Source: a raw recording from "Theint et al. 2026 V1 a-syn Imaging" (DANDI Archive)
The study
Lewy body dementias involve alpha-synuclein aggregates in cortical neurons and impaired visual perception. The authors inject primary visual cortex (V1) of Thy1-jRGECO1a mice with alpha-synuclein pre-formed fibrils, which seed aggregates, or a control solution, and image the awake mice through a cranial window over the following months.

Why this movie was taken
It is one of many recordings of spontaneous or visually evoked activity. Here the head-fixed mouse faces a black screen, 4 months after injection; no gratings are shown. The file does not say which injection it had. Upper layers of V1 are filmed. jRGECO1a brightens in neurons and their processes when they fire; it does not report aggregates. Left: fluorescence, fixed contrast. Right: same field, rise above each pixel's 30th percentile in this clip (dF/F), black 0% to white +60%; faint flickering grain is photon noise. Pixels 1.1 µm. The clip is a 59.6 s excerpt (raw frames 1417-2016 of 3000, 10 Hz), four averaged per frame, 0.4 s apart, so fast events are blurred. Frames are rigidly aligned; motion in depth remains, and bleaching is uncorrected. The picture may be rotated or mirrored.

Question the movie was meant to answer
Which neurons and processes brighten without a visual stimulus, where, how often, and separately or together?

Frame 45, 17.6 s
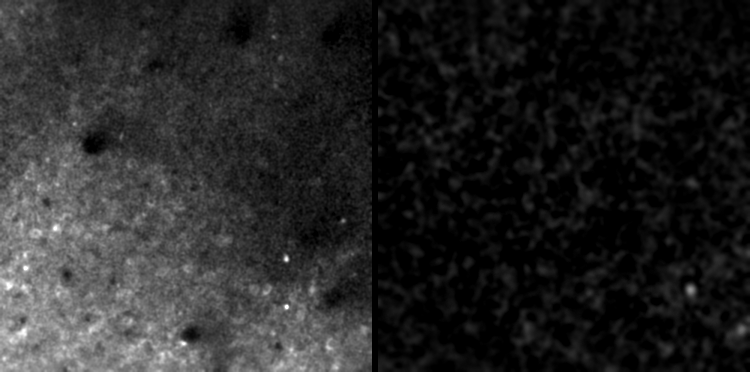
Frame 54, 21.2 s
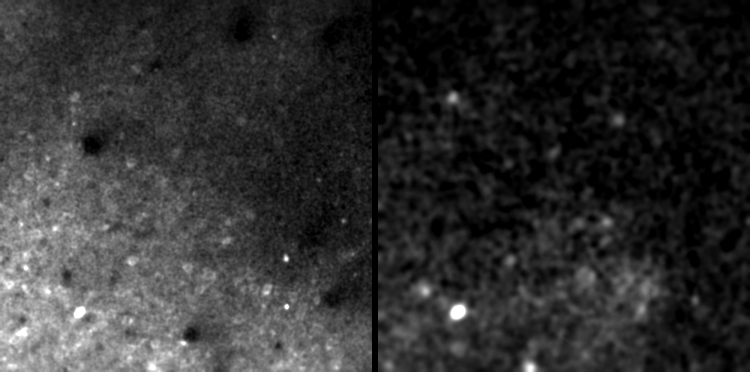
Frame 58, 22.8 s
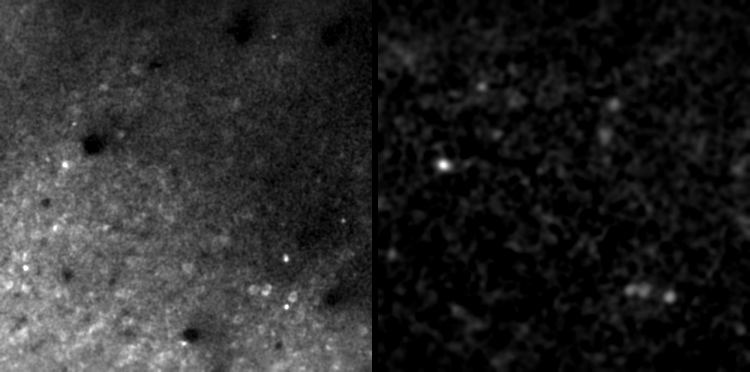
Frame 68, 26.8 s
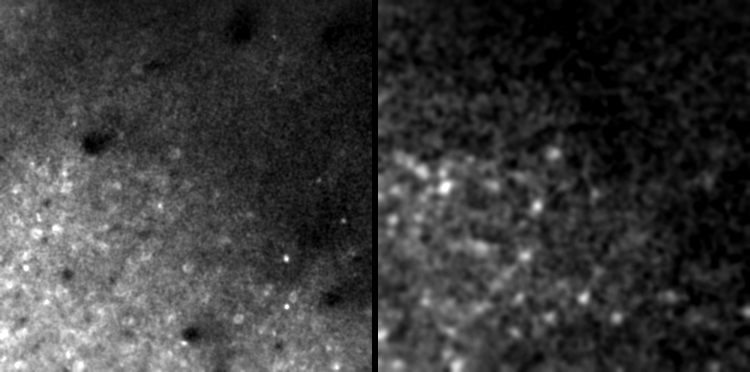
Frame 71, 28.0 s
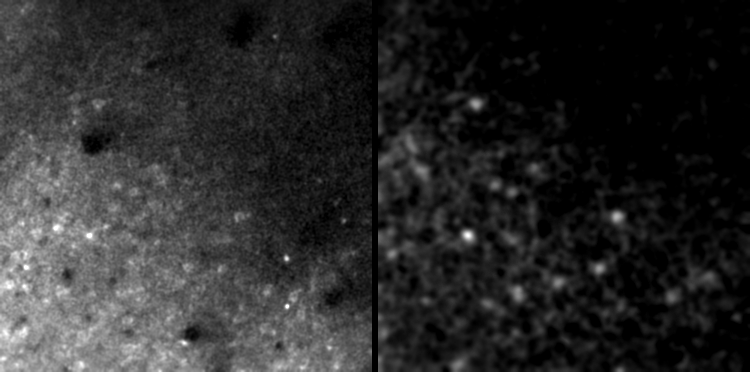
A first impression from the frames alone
Upper and lower neuropil sometimes move in opposite directions. Seen (notes and frames): the upper field rises while the lower is low at 10.8, 18.8, 33.6-34.0 and 44.4 s. The balance reverses at 19.6 and 26.8-27.2 s. At 34.0 s the upper glow comes with several upper cells, which favours real activity there. The functional border resembles the resting bright/dim border. Inference: the plane may cut different depths (nearer layer 1 in the dim part) or territories with different drive. If so, this could be separate input to superficial processes. A tilt of the focal plane or a vessel's shadow is the main competing explanation.

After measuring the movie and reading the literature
Brain-tissue glow tilts in all six movies
The diffuse glow of mouse visual cortex sometimes favours the top of the picture and sometimes the bottom, but a similar smooth tilt appears in all six movies and does not need the bright/dim border, so it is probably ordinary, spatially graded brain activity, perhaps with some brightness artefact mixed in.

Three things needed for a firm cause could not be tested: depth motion (no z-stack), a calcium-independent channel, and running or pupil. One test also came out against a simple neural reading: static texture outside active cells brightens with the tilt, at slope 0.55 where a pure brightness change gives 0.90.

The leaning itself is real. All eight named moments lean as the reader said: at 34.0 s the upper half is 11.1% above baseline and the lower 2.5%; at 26.8 s the values are 3.2% and 12.0%, with noise near 0.25%. But the halves seldom move in opposite directions. One field-wide mode carries 69% of the variance and the opposing one 11.6%. Of 102 steps in which both halves change by more than 1%, 85 agree and 17 oppose.

The bright/dim border is not needed. In this movie a straight gradient explains 90.2% of the opposing map, and resting brightness adds nothing, although the two are hard to separate in this one field. All five other movies have a smooth gradient as leading residual mode, unrelated to brightness in four. Against this, the grating movie's mode does follow brightness, and so do the second modes of the other four.

Neuropil that loses coherence with distance gives such gradients. Correlation falls from 0.88 to 0.50 across the field, and random fields with that decay produce planar modes. Slow decay in mouse V1 neuropil is published (PMC5519560). Yet in main the mode is larger and more vertical than isotropic decay predicts; three of six movies exceed the range in size and three in direction. Something directional is added: field orientation, or a scan-axis effect.

Active cells support a neural part. Their imbalance follows the neuropil's in six of six movies (r 0.30-0.72). In main this comes from the lower cells, and two upper glows, at 10.8 and 18.8 s, have one active upper cell each. The reader's argument from upper cells at 34.0 s therefore does not cover every event.

The texture scaling occurs left-right too in main (0.45), where slow-axis drift would not reach, and activity in proportion to indicator would produce it as well. I give a brightness artefact 0.15 and depth motion 0.1; published work shows axial shifts can alter fluorescence.

Processing: I recomputed dF/F from the fluorescence panel, so the display did not create the leaning; masking active cells changes little (r=0.974). The 30th-percentile baseline sets the zero, so signs around zero are conventional. Four-frame averaging hides events faster than 0.4 s, and 59.6 s is a small excerpt. Rigid alignment leaves depth motion.

The source paper could not be read, treatment is unknown, and nothing here bears on alpha-synuclein.

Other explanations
1) Multiplicative brightness change (laser or detector drift within a frame, blood absorption, collection): about 0.15 as main cause. For: static texture gain follows the top-bottom difference with slope 0.55±0.12 in main (0.35-0.93 in all six), where an injected pure brightness tilt gives 0.90; vertical excess in 3 of 6. Against: in main the same scaling holds left-right (0.45±0.11), which slow-axis drift cannot make if rows are the fast axis (assumed); slope is about half of a pure gain. Activity in proportion to local indicator would also scale texture, so this test does not separate the two. In other3 the vertical/horizontal slopes are 0.93/0.13, which fits a row-axis component there. Fine row fluctuations in left and right halves are uncorrelated (r about 0) but that excludes only narrow bands. Six puncta were inconclusive: slopes -0.72 to +0.33, two at the display ceiling.

2) Depth motion or tilt: about 0.1. Cannot be tested directly (no z-stack or axial control). Against: shifts and texture gain predict little (cross-validated R2 0.10 main, -0.15 to 0.16 others); fine pattern does not repeat between halves in main (r=0.021, null 0.002±0.018) while lateral shifts do (0.165, 0.148). For: it does repeat in other2 0.268, other4 0.165, other3 0.102, other6 0.088.

3) Distinct input on either side of the border: about 0.05. No added variance in main; but collinear here, other4 gains (R2 0.72 to 0.84) and second modes elsewhere follow brightness.

4) Scan timing: about 0.02. Gradient vs derivative of global signal r=0.01 main, |r| up to 0.17.

5) Travelling waves: about 0.03, untested below 0.4 s; top-bottom correlation peaks at zero lag in 6 of 6, slightly skewed in other4 (0.34 vs 0.50).

6) Photon noise: excluded.

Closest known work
PMC5519560 (passages opened), nearest: two-photon neuropil in mouse V1 layer 2/3. Same: neuropil highly coherent across the field, noise correlation falling slowly with distance (about 11% at 200 µm), lower in quiet wakefulness than light anaesthesia. Differs: OGB/GCaMP6s, gratings, about 200 µm; no opposing-halves mode in the passages read. Our correlation falls faster (0.88 to about 0.7 near 200 µm), with different methods. Left as new: only the description of a residual gradient in jRGECO1a fields, a minor extension.

PMC7318612 (passages opened): axial shifts of several microns change fluorescence of small structures in awake mouse V1; supports rival 2. Differs: boutons, and has a second-channel reference volume.

PMC11888233 (abstract only): locomotion-related modules in V1; a lead only.

PMC8643497 (abstract only): cortical circuit dysfunction with alpha-synuclein; no link to this finding seen.

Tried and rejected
Brightness added to the plane fit: no gain in main. Gradient predicted from shifts and texture gain: little. Scan timing and wave lag: null at 0.4 s. Puncta: inconclusive. Per-cell score: borderline in main (p=0.066), above its strictest null only in other6, other2 and other5; not computable in other4; replaced by counts, which use a threshold and are clear in 6 of 6. Isotropic surrogate: reproduces the shape but not the size or direction in main. Linear texture gain, with an injected tilt as positive control: came out against a purely additive glow. Source paper unavailable.

